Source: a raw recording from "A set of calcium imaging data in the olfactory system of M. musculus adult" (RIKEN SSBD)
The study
In vivo two-photon GCaMP imaging of the adult mouse olfactory system, from sensory neurons to mitral/tufted (M/T) cells, comparing activity during nasal airflow (natural breathing, artificial sniffing or continuous flow) and during odors at several dilutions.

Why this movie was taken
It is one of a series testing amyl acetate/valeraldehyde mixtures under periodic or continuous airflow. Here: olfactory bulb M/T cells (dendrites in glomeruli, inferred), mixture 'AAval' 1:100000 (from file label; proportions unknown), periodic airflow, one artificial sniff per 0.6 s (inferred). GCaMP variant and mouse line are not given. Both panels show the same 509 x 24 µm strip, 0.66 µm per displayed pixel. Top: fluorescence, gray, lightly smoothed. Bottom: dF/F against the mean of 41-46 s, 4 µm blur: black no change, red +30%, yellow +80%, white +150% or more, blue -25%, cyan -50%. 188 frames, 0.106 s apart, each the mean of 3 scans, cover 41.0-60.8 s of a 315 s recording. Stimulus times are not recorded; onset of the first of six presentations, about 48 s, is inferred from other trials. Motion and bleaching are uncorrected and detector offset is not subtracted, so drift or movement can also change the colors. No structure is labeled. The recording was not chosen for its content and may be uneventful.

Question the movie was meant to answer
Does M/T fluorescence change with the sniff cycle or around the presumed odor time, and if so where, when and in which direction?

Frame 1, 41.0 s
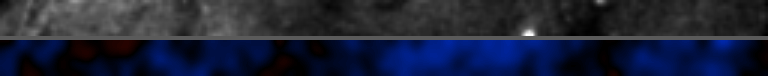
Mitral and tufted (M/T) cells are the output neurons of the olfactory bulb. Each usually sends one apical dendrite into a glomerulus, where it receives glutamate from sensory axons that share one odorant receptor. Local interneurons there restrain both the axon terminals and the dendrites. Work elsewhere shows that many sensory neurons also respond to the mechanical force of airflow, so M/T cells can follow sniffing without added odor. GCaMP reports the calcium that enters as these dendrites depolarize and fire. The experiment asks how a dilute amyl acetate/valeraldehyde mixture alters activity already paced by a sniff every 0.6 s.

The cells are now in the presumed pre-odor period. Calcium signal lies modestly below its 41-46 s mean in much of the strip, most clearly in two domains roughly 110 and 80 µm wide, while other neuropil sits near its mean. Those widths suit glomeruli, so the dendrites there may share a low point of the sniff cycle or a slower lull; one frame cannot separate these from tissue movement. The diffuse fluorescence fits dendritic neuropil. The dark gap could be a vessel or a space between glomeruli, and the compact bright spot, under 10 µm, is possibly a small soma or a strongly labeled process.

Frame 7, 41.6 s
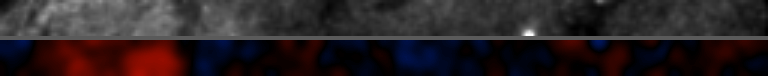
The M/T dendrites complete one fast calcium cycle, which supports reading the earlier low as a trough in a rhythm rather than a slower lull. From that trough, calcium signal climbs within 0.1 s in the brighter neuropil at one end, spreads over the whole strip by 41.2 s at about +8-16%, and falls below the mean by 41.4-41.5 s. The next rise begins about 0.5 s after the first, close to the 0.6 s sniff period, though one cycle is not proof.

Now one domain about 100 µm wide leads at about +9-14%, ending sharply at a dark gap, while its neighbors remain near or slightly below their mean. On the previous rise, the far end also lagged and stayed raised longer. Probably each glomerulus receives sniff-locked input at its own phase, and local inhibition helps end it. The compact bright spot holds its place, arguing against large sideways drift, but small focus shifts could still contribute.

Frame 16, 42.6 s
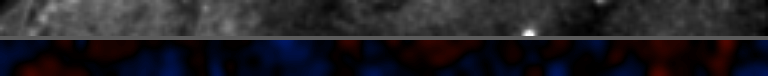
The M/T dendrites go through two more calcium cycles, with broad peaks near 41.8 and 42.4 s on either side of a trough at 42.1 s. Together with the 41.2 s peak, this spacing makes pacing at the 0.6 s sniff period much more likely, before any presumed odor.

The order across the strip also partly repeats. The domain that led at 41.6 s is back near its mean by 41.8 s, when its neighbors reach roughly +7-12%, and it is slightly below its mean at 42.0 s while the far half is still at it. On the next rise, the dendrites just across the dark gap are already at about +14% at 42.3 s, when the far end is only at its mean; the far end catches up over the next one or two samples. This supports glomerulus-specific phase, probably from different input latencies and local inhibition.

The trough reaches about -15% in the neuropil beyond the gap. Small sniff-linked focus shifts could add to it, though falling calcium can account for a change of this size. By 42.6 s most dendrites are near their mean again.

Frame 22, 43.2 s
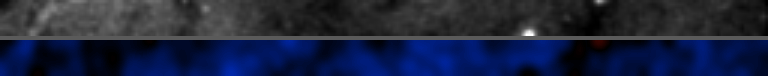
The M/T dendrites run through a fourth calcium cycle, peaking near 43.0 s between troughs at 42.7 and 43.2 s. Peaks have now come about 0.6 s apart since 41.2 s, all before the presumed odor, so airflow alone probably paces these cells.

The rise again begins beside the dark gap, where dendrites on its far side are back at their mean at 42.8 s and reach roughly +11-12% by 42.9-43.0 s. The far end of the strip follows one frame later. The fall does not repeat its earlier order: this time the neuropil flanking the gap stays raised longest at 43.1 s, while much of the far half is already near or below its mean. Onset order therefore looks steadier than decay order, perhaps because inhibition varies between sniffs or frames sample each cycle differently.

At 43.2 s nearly all the neuropil is low, while the compact bright spot stays near its mean. That argues against a uniform brightness change, but sniff-linked movement could still deepen the trough.

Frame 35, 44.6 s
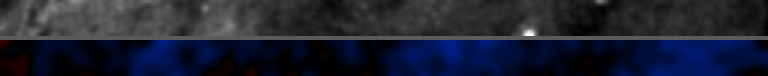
The M/T dendrites stay locked to the sniff rhythm, still before the presumed odor. Calcium signal starts low at 43.2 s, is near or modestly above its mean over most of the strip at 43.6 s, low again at 43.9 s and raised at 44.1-44.2 s. These highs, about 0.6 s apart, extend the earlier series.

The far domain, beyond the gap next to the compact bright spot and about 85 µm wide, is marginally strongest at 43.6 s, at roughly +8%. On the next rise it is the last to respond. At 44.1 s the near-end dendrites flanking the first dark gap lead at about +16% while the far domain is still slightly low, and at 44.2 s it is near its mean when most other neuropil is at about +6-11%. Each glomerulus probably varies in phase or gain between sniffs, though coarse sampling of each cycle could also do this.

By 44.4-44.6 s most dendrites are low, with a return to the mean only at the opposite end. A second bright structure cut by the strip's edge dims at 44.0 s and brightens at 44.4 s; being clipped, it probably reports slight tissue movement there rather than calcium.

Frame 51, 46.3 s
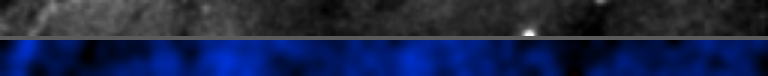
The M/T dendrites go through three more calcium cycles with no sign of an odor effect, as expected before the presumed onset. Most neuropil is low at 44.6, 45.1, 45.8 and 46.3 s, with raised phases near 44.8-44.9, 45.4 and 46.0 s, which fits the earlier 0.6 s series, so sniff airflow probably still paces them.

The pattern differs between cycles. At 44.9 s the domain before the dark gap and the far end are raised, while neuropil just across the gap has already fallen to or below its mean. At 45.4 s the rise is broad and strongest, about +12% with a local maximum near +18%, in the domain before the compact bright spot; at 46.0 s the far end dominates at about +15%. Differences in glomerular latency and inhibition could produce this, but sampling different phases could too.

The second bright structure at the strip's edge dims at 45.4 s while surrounding neuropil brightens. Movement may carry it out of view, but a uniform brightness change cannot explain both. At 46.3 s the trough reaches about -16% just across the gap.

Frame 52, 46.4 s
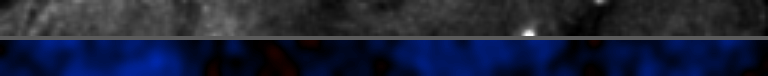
The M/T dendrites are starting to leave the 46.3 s trough, but only some of them. Over about 120 µm of neuropil around the dark gap nearer the brighter end, mainly on its far side, calcium signal recovers from as low as -16% to near its mean within 0.1 s, with small patches just above it. On either side, domains about 85 and 110 µm wide remain low, at about -7 to -11%, as does much of the neuropil beyond the compact bright spot.

With the last broad rise at 46.0 s, this fits the early phase of the next sniff cycle, still before the presumed odor. Dendrites beside the gap also led at 42.3 s and reached their mean first at 42.8 s, which modestly supports a repeatable onset order, probably from earlier sensory input to that glomerulus. The bright spot holds its place, but oblique processes at the near end sharpen, so a slight focus or tissue shift may contribute there.

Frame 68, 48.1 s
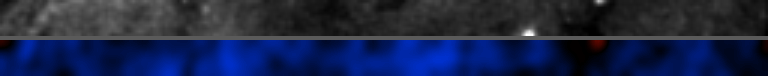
The M/T dendrites complete three more sniff-paced calcium cycles, and at about the presumed odor onset they are simply in another trough. Calcium signal is raised near 46.6, 47.2 and 47.8 s and low at 46.9, 47.5 and 48.1 s, which fits the 0.6 s rhythm. The 48.1 s low, about -14% in neuropil across the dark gap and before the compact bright spot, resembles earlier troughs, so it is not evidence of odor inhibition.

Cycle strength varies. The early recovery around the gap at 46.4 s grows into that cycle's early peak there, about +11-12% at 46.5-46.6 s, while the near end hardly rises. At 47.2 s nearly all the neuropil is raised, most strongly at the near end and least in the far domain, which lags.

The second bright structure brightens at 46.9 and 48.1 s, when the neuropil is low, but not at the other troughs, and over the cycles so far its flicker tends weakly with the neuropil rather than against it. Landmarks shift sideways by only about 0.1 µm at the sniff rate, so sideways movement is unlikely to create this rhythm; small focus shifts cannot be excluded. In companion recordings of the same strip under continuous airflow the 0.6 s rhythm is absent, which supports airflow pacing.

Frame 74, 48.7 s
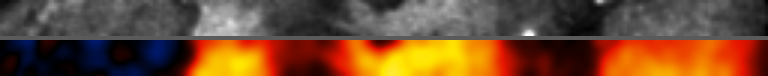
Three groups of M/T dendrites suddenly respond far beyond the sniff rhythm, probably to the first odor to reach the sensory neurons. The preceding cycle was ordinary, rising to roughly +13-16% at 48.3-48.4 s and falling below the mean by 48.6 s. Within the next 0.1 s, domains about 50 and 110 µm wide reach about +65% on average, locally above +80%, and a third, about 90 µm wide beyond the bright spot, reaches about +50%.

All three start together, at the usual early point of a sniff cycle, so inhalation may carry the odor in and synchronize glutamate release from the sensory axons; timed odor delivery could set the moment as well. If odor began near 48 s, its effect missed one sniff.

The sharp borders strengthen the glomerular reading. The near-end domain, though sniff-modulated earlier, stays near or slightly below its mean, so its receptor probably responds weakly to this mixture; that is not evidence of inhibition. Landmarks hold position, so movement cannot readily explain such large, selective rises.

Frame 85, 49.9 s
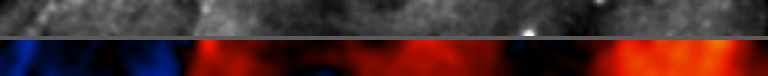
The odor-responsive M/T dendrites now give two large calcium bursts about 0.6 s apart. Signal in all three domains climbs from the 48.7 s onset to about +120-130% at 48.9 s, falls to between +36 and +66% by 49.3 s, returns almost as high at 49.5 s and falls again by 49.9 s. The spacing matches the sniff period, and the peaks fall when the airflow rhythm would have peaked, so each inhalation may bring a fresh pulse of odor. Sniffing alone is not needed, however: in companion recordings of this strip under continuous airflow, the same odor pair also evokes two peaks 0.59 s apart, with a shallower dip. Pulsed odor delivery therefore probably sets the pair, and periodic airflow may deepen the fall between them.

The far domain rose least at 48.7 s but stays highest on both falls, still about +37% at 49.9 s against roughly +16% in the other two. Later or longer receptor input, or weaker local inhibition, could explain this.

The near-end dendrites peak at about +10-20% and fall below their mean between, only slightly above their ordinary swing, supporting weak odor input there. The part nearest the responding glomeruli may also collect out-of-focus light. Neuropil around the compact bright spot reaches about +60% and then returns to its mean, from its own processes or light from neighboring glomeruli.

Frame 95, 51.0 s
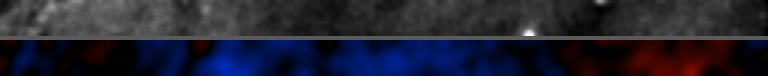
The odor-driven bursts end after two, and the M/T dendrites return to the airflow rhythm, but not all in the same way. On the next sniff, near 50.1 s, the two domains closer to the near end reach only about +11%, little different from the weakly responsive near-end dendrites, and by 50.4-50.5 s they are about 11-14% below their mean. The lower signal at 49.9 s therefore probably reflected fading drive, as odor left the epithelium or receptor neurons adapted, with local inhibition possibly helping.

The far domain recovers last. It holds about +26-28% at 50.1-50.2 s, drops close to its mean at 50.4 s, then regains about +15% at 50.7-50.9 s. Its calcium thus still follows the sniff from a raised level, which fits residual receptor input better than slow calcium clearance alone.

Elsewhere that rise nearly fails: the other two responsive domains reach only about +2% and -1%, against pre-odor peaks averaging about +10-12%, though three frames span the expected peak. The near end is weak too, so this single sniff cannot separate odor-evoked suppression from ordinary variation. The troughs themselves are only slightly deeper than before odor.

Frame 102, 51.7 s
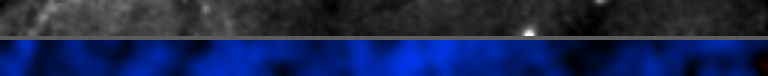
The M/T dendrites complete another sniff cycle, and the last odor-raised domain settles back. At 51.0 s the far domain is still slightly raised, about +6%, while most neuropil is low. By 51.1 s it joins the trough, near or slightly below its mean. The next rise comes at 51.4-51.5 s, on the 0.6 s rhythm, and by 51.7 s nearly all the neuropil is about 9-17% low, including the far domain, so its residual odor drive has probably faded.

The 51.4 s rise is uneven. The near end and the far domain each reach about +8%, but the two nearer odor-responsive domains do not: dendrites across the dark gap reach about +3%, and those before the compact bright spot stay at or below their mean, then fall to about -17%, deeper than any of their pre-odor troughs. After the weak response at 50.7 s, this is a second sniff in which they are reduced. Local inhibition, adapted receptor input or a slow afterhyperpolarization could do this; the frames do not distinguish them.

The second bright structure brightens at 51.1 and 51.6 s as neuropil falls, but its flicker has no fixed relation to the rhythm and tissue hardly shifts sideways, so movement probably explains little of it.

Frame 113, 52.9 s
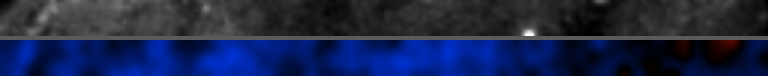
The M/T dendrites run through two more sniff-paced calcium cycles, with raised phases near 51.9-52.0 and 52.6 s between lows at 51.7, 52.2 and 52.9 s, so airflow probably still drives them at the 0.6 s rhythm.

The two nearer odor-responsive domains again respond weakly. At 51.9-52.0 s the near end and far domain reach roughly +6-11%, but the dendrites before the compact bright spot, about 100 µm wide, only come back to their mean, and those across the dark gap reach about +5%. Both join a modest, nearly strip-wide rise of about +3-6% at 52.6 s. Their peaks have now been below the pre-odor average of about +10-12% for four sniffs, and their troughs, about -15 to -17%, are slightly deeper. Adaptation or local inhibition after the odor is therefore more plausible than ordinary variation.

The far domain falls last, holding about +7% at 52.1 s and staying near its mean at 52.9 s. It also lingered at 42.0 s, so a late phase intrinsic to that glomerulus may explain this better than leftover odor. The second bright structure stays dim in the 52.9 s trough, so its opposition to the neuropil is not strict.

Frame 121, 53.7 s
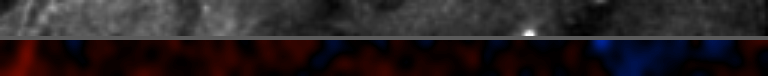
The M/T dendrites keep following the sniff rhythm, and the far domain shows its own delayed phase. Most neuropil leaves the 52.9 s trough, rises to about +4-9% at 53.2 s, is low again by 53.4-53.5 s and starts up at 53.7 s. The far domain joins the 53.2 s rise but holds about +8% at 53.3 s while others are at or below their mean. It is only slightly low at 53.4 s, when the rest is at about -10%, reaches its own low at 53.5 s, and is still below its mean at 53.7 s as the others recover. Lagging on both the fall and the next rise favors a glomerulus-specific delay, probably slower receptor input or different inhibition, over leftover odor.

The dendrites before the compact bright spot rise with their neighbors at 53.2 s but reach only about +5%, and those across the dark gap about +7%, both still below their pre-odor averages, so any post-odor weakening is easing rather than gone.

The second bright structure dims at 53.2 s and brightens at 53.3 s, too irregular to follow either calcium or the sniff. The edge of the near end, where oblique processes lie, is raised to about +8% at 53.7 s; small tissue shifts may contribute there.

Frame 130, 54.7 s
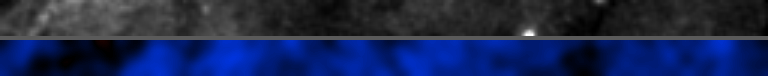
The M/T dendrites pass through two more sniff-paced lows, with no renewed odor response. Calcium signal falls from a weak rise at 53.7 s to about -8 to -17% across nearly the whole strip at 54.0-54.1 s, recovers only to about +1-6% in most domains at 54.3-54.4 s, and is as low again by 54.7 s. The 0.6 s spacing still fits airflow pacing. These troughs are slightly deeper than most pre-odor ones, and the peaks are lower in the near end as well as in the odor-responsive domains.

The far domain stays near its mean at 53.9 s while the near half falls, but it rises with the others at 54.3 s and is low with them at 54.6 s, so its delay is not resolved on every sniff; a lag shorter than the 0.1 s between frames would be caught only sometimes. Now a near-end domain about 60 µm wide lags, slightly low at 54.3 s and about +6-9% at 54.6 s, perhaps from later sensory input on that sniff.

At 53.7 and 54.3 s the near edge brightens as its oblique processes change outline. That edge rises on most sniffs, as the dendrites do, so calcium probably accounts for most of it, with slight tissue movement possible.

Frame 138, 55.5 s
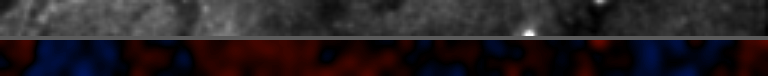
The M/T dendrites complete another ordinary sniff cycle and begin the next, with no renewed odor response. Calcium signal leaves the 54.7 s trough, reaches only about +1-8% across most of the strip at 55.0 s, and falls to about -8 to -12% by 55.2 s. It is rising again at 55.5 s, so airflow probably still paces these cells at 0.6 s.

The near-end dendrites lag again. At 55.0 s they are mostly near their mean while neuropil across the dark gap is already at about +6%; at 55.1 s they reach about +4% as that neuropil falls back to its mean. At 55.5 s a patch about 50 µm wide there is still slightly low, while roughly 140 µm of neuropil beyond the gap leads at about +5%. After the similar delay at 54.3-54.6 s, this favors later receptor input to that glomerulus, though sniff-locked movement of the oblique processes may contribute. The far domain falls with the others by 55.2 s but is again slightly low at 55.5 s as the leaders rise, so its lag shows here on the rise only.

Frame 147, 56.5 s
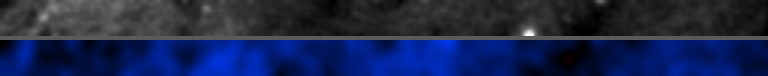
The M/T dendrites go through two more deep sniff-paced lows with a rise between them, and nothing resembles the 48.7 s odor bursts. After a weak rise at 55.5-55.6 s, calcium signal falls to about -15 to -19% at 55.8 s just across the dark gap and before the compact bright spot, its deepest points. It is back near its mean by 56.0 s, raised at 56.1-56.2 s and nearly as low at 56.5 s, so the 0.6 s airflow rhythm continues.

The near-end dendrites, which barely responded to the odor, now give the strongest rise. They are still low at 55.6 s, but at 56.1 s they rise with their neighbors and reach about +14% beside the gap, locally +19%, so the consistent input delay I proposed there is less likely. They then stay raised at 56.2 s as neuropil across the gap returns to its mean. Gain and decay probably vary from sniff to sniff, through receptor input or local inhibition, though the nearby oblique process changes outline, so movement may contribute.

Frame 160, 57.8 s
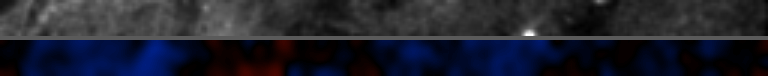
The M/T dendrites go through two more sniff-paced calcium cycles, still without a second odor response. Strip-wide lows at 56.5, 57.1 and 57.6-57.7 s, about 0.6 s apart, alternate with rises at 56.8 and 57.3-57.4 s, and a third rise is starting at 57.8 s.

Dendrites just across the dark gap often lead. At 56.7 s about 130 µm of neuropil there is already at roughly +4%, and at 57.8 s a patch about 55 µm wide is just above its mean, while much of the near end is still low. Having also led at 42.3 and 55.5 s, this glomerulus probably receives airflow-driven input early. Near-end dendrites trail on those two rises, but on the one between, part of the near end beside the gap is first, about +6% at 57.2 s while the far half is still low. Their timing therefore varies between sniffs rather than following a fixed delay.

Dendrites before the compact bright spot reach about +9% at 57.4 s, close to their pre-odor average, so any weakening of their sniff peaks after the odor had largely passed.

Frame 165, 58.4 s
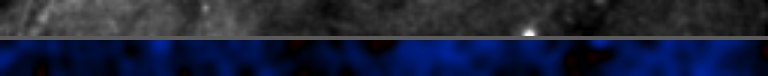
The M/T dendrites complete another ordinary sniff cycle, still without a second odor response. The rise that began just across the dark gap at 57.8 s spreads to nearly the whole strip by 57.9 s, at about +1-7% and strongest, about +10%, where it began. It ends in a trough of roughly -10 to -15% at 58.3 s, then eases by 58.4 s as the next cycle probably begins. This low follows the 57.6-57.7 s one by close to the 0.6 s sniff period.

The near-end dendrites lag on both sides of the cycle: they are low at 57.8 s while the early patch leads, then a domain about 65 µm wide stays modestly raised at 58.2 s after almost all other neuropil has fallen. That strengthens a variable tendency toward later receptor input or slower decay there. Neuropil between this domain and the gap hardly rises, is back at its mean by 58.0 s and is low at 58.2 s, so the near end may contain two glomeruli, though movement of the gap's edge could contribute.

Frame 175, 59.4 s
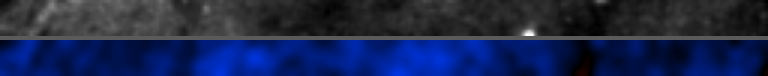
The M/T dendrites complete two more ordinary sniff cycles, with no second odor response. Calcium signal rises to about +8-10% in the stronger domains at 58.6 s and again at 59.1-59.2 s, with nearly strip-wide lows at 58.9 and 59.4 s that reach -14 to -16% there, so airflow probably still paces them at 0.6 s.

The far domain, about 90 µm wide, lags on both cycles. It is near its mean at 58.6 s while most neuropil is high, then reaches about +5% at 58.7 s as the near end falls below its mean. At 59.1 s dendrites just across the dark gap are strongest, and the far domain fills in at 59.2 s. Fitting whole cycles, it peaks on average about 40-50 ms after the dendrites across the gap, less than one frame, which explains why single sniffs show the lag only sometimes. Later receptor input to that glomerulus is the simplest cause. The near-end dendrites fall early this time, which weakens slower decay there.

Averaged over whole sniffs since 51.5 s, calcium in the two nearer odor-responsive domains sits about 4% below its pre-odor level, and the near end 2-3% below. Bleaching or focus drift could give the shared part. In companion recordings of this strip the drop is 6-7% and almost confined to odor-responsive domains, so some lasting suppression after odor is plausible.

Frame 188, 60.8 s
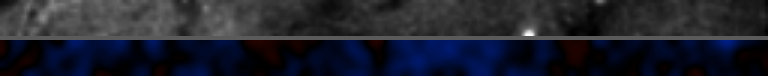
The M/T dendrites end the movie in their ordinary airflow rhythm, with no second odor response. Calcium signal is low across the strip at 59.4 s and about -6 to -17% at 60.1 s, and low again at 60.6-60.7 s, with rises at 59.7-59.8 and 60.4 s. By 60.8 s it is partly recovering, probably as the next sniff begins.

Dendrites just across the dark gap lead again, already about +4% at 59.6 s. Those before the compact bright spot are only at their mean then, but hold about +6-7% at 59.7-59.8 s as the leaders fall back. This supports different input latencies among glomeruli. At 60.4 s nearly all rise together, to about +10-12% in the nearer odor-responsive domains and less elsewhere, so I see no progressive loss of response.

Overall, sniff modulation is widespread, while the presumed odor drove three domains in two bursts and left the nearer two with weaker sniff peaks for several cycles. The tissue shifts sideways by only about 0.1 µm at the sniff rate, so sideways movement is not the main source of the rhythm. A single presentation cannot show repeatability within this recording.

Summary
Mitral and tufted cells receive glutamate in glomeruli from sensory axons sharing one odorant receptor, and local interneurons shape that drive. From 41.2 s, before the presumed odor, their calcium signal rose and fell every 0.60 s across nearly the whole strip, typically to between +5 and +15% and down to -7 to -17%. Detector offset is not subtracted, so true fractional changes are probably larger. Airflow-driven sensory input, known from other work (PMC7378796), probably paces this rhythm: in two companion recordings of the same strip under continuous airflow it is absent. Landmarks shift sideways by only about 0.1 µm at the sniff rate, so lateral movement adds little; focus shifts remain possible.

At 48.7 s three domains, probably glomeruli, rose together at an early point of a sniff cycle. They reached about +120-130% at 48.9 s, fell to +36-66% by 49.3 s, rose almost as high at 49.5 s and fell again by 49.9 s. The near-end dendrites rose only slightly above their ordinary swing. By 50.1 s the two nearer domains were back in the ordinary range, but for about four sniffs from 50.7 s their peaks were small, about +2-5% on average against +10-12% before. The far domain stayed raised in part until 51.0 s. Sniff cycles then continued to 60.8 s, with no second odor response.

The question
The movie answers partly. M/T fluorescence does change with the sniff cycle: repeated highs (41.2, 41.8, 42.4, 43.0 s) and lows (42.1, 42.7, 43.2 s) span most of the strip, before and after the odor. Around the presumed odor time it increases strongly in three domains, from 48.7 to 49.9 s, in two bursts 0.59 s apart. The bursts match the sniff period, but the same odor pair gives two peaks with the same spacing under continuous airflow, so pulsed odor delivery, not sniffing alone, probably sets them. I saw no fast odor-evoked decrease. A small, slow one is likely: the two nearer responsive domains average about 4% below their pre-odor level after 51.5 s, against 2-3% at the near end, and 6-7% below in companion recordings where the near end does not drop. Movement cannot readily explain the large, sharply bordered rises. With no stimulus or airflow trace, odor latency and exact sniff phase remain unresolved.

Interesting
First, airflow timing differs between domains. Fitted over all cycles, dendrites just across the dark gap peak about 50 ms before the far domain before odor and about 35-40 ms before it afterward, with the same order in a second periodic recording. Receptor-specific input latency could cause this; onset latency depends on the glomerulus in other bulb neurons (PMC6397951). Confidence is moderate, since the lag is shorter than one frame and single sniffs vary; unaveraged scans aligned to recorded airflow, with motion correction, would test it.

Second, airflow and odor sensitivity separate. The near-end dendrites follow sniffs, locally reaching +19% at 56.1 s, yet respond little to odor here. Under continuous airflow they rise about 18-26% during the odor, so their input is weak rather than absent. Their receptor may bind this mixture poorly. Confidence is moderate; test each component at several concentrations, and image the sensory axons.

Third, the large response lasts only two bursts, the far domain recovers last, and the nearer two then respond weakly to sniffs. Brief odor delivery, receptor adaptation or inhibition could produce this, while residual receptor input could prolong the far domain. I am confident in the time course but not the cause; compare all six presentations with a photoionization trace, axon imaging and local inhibitory blockade.

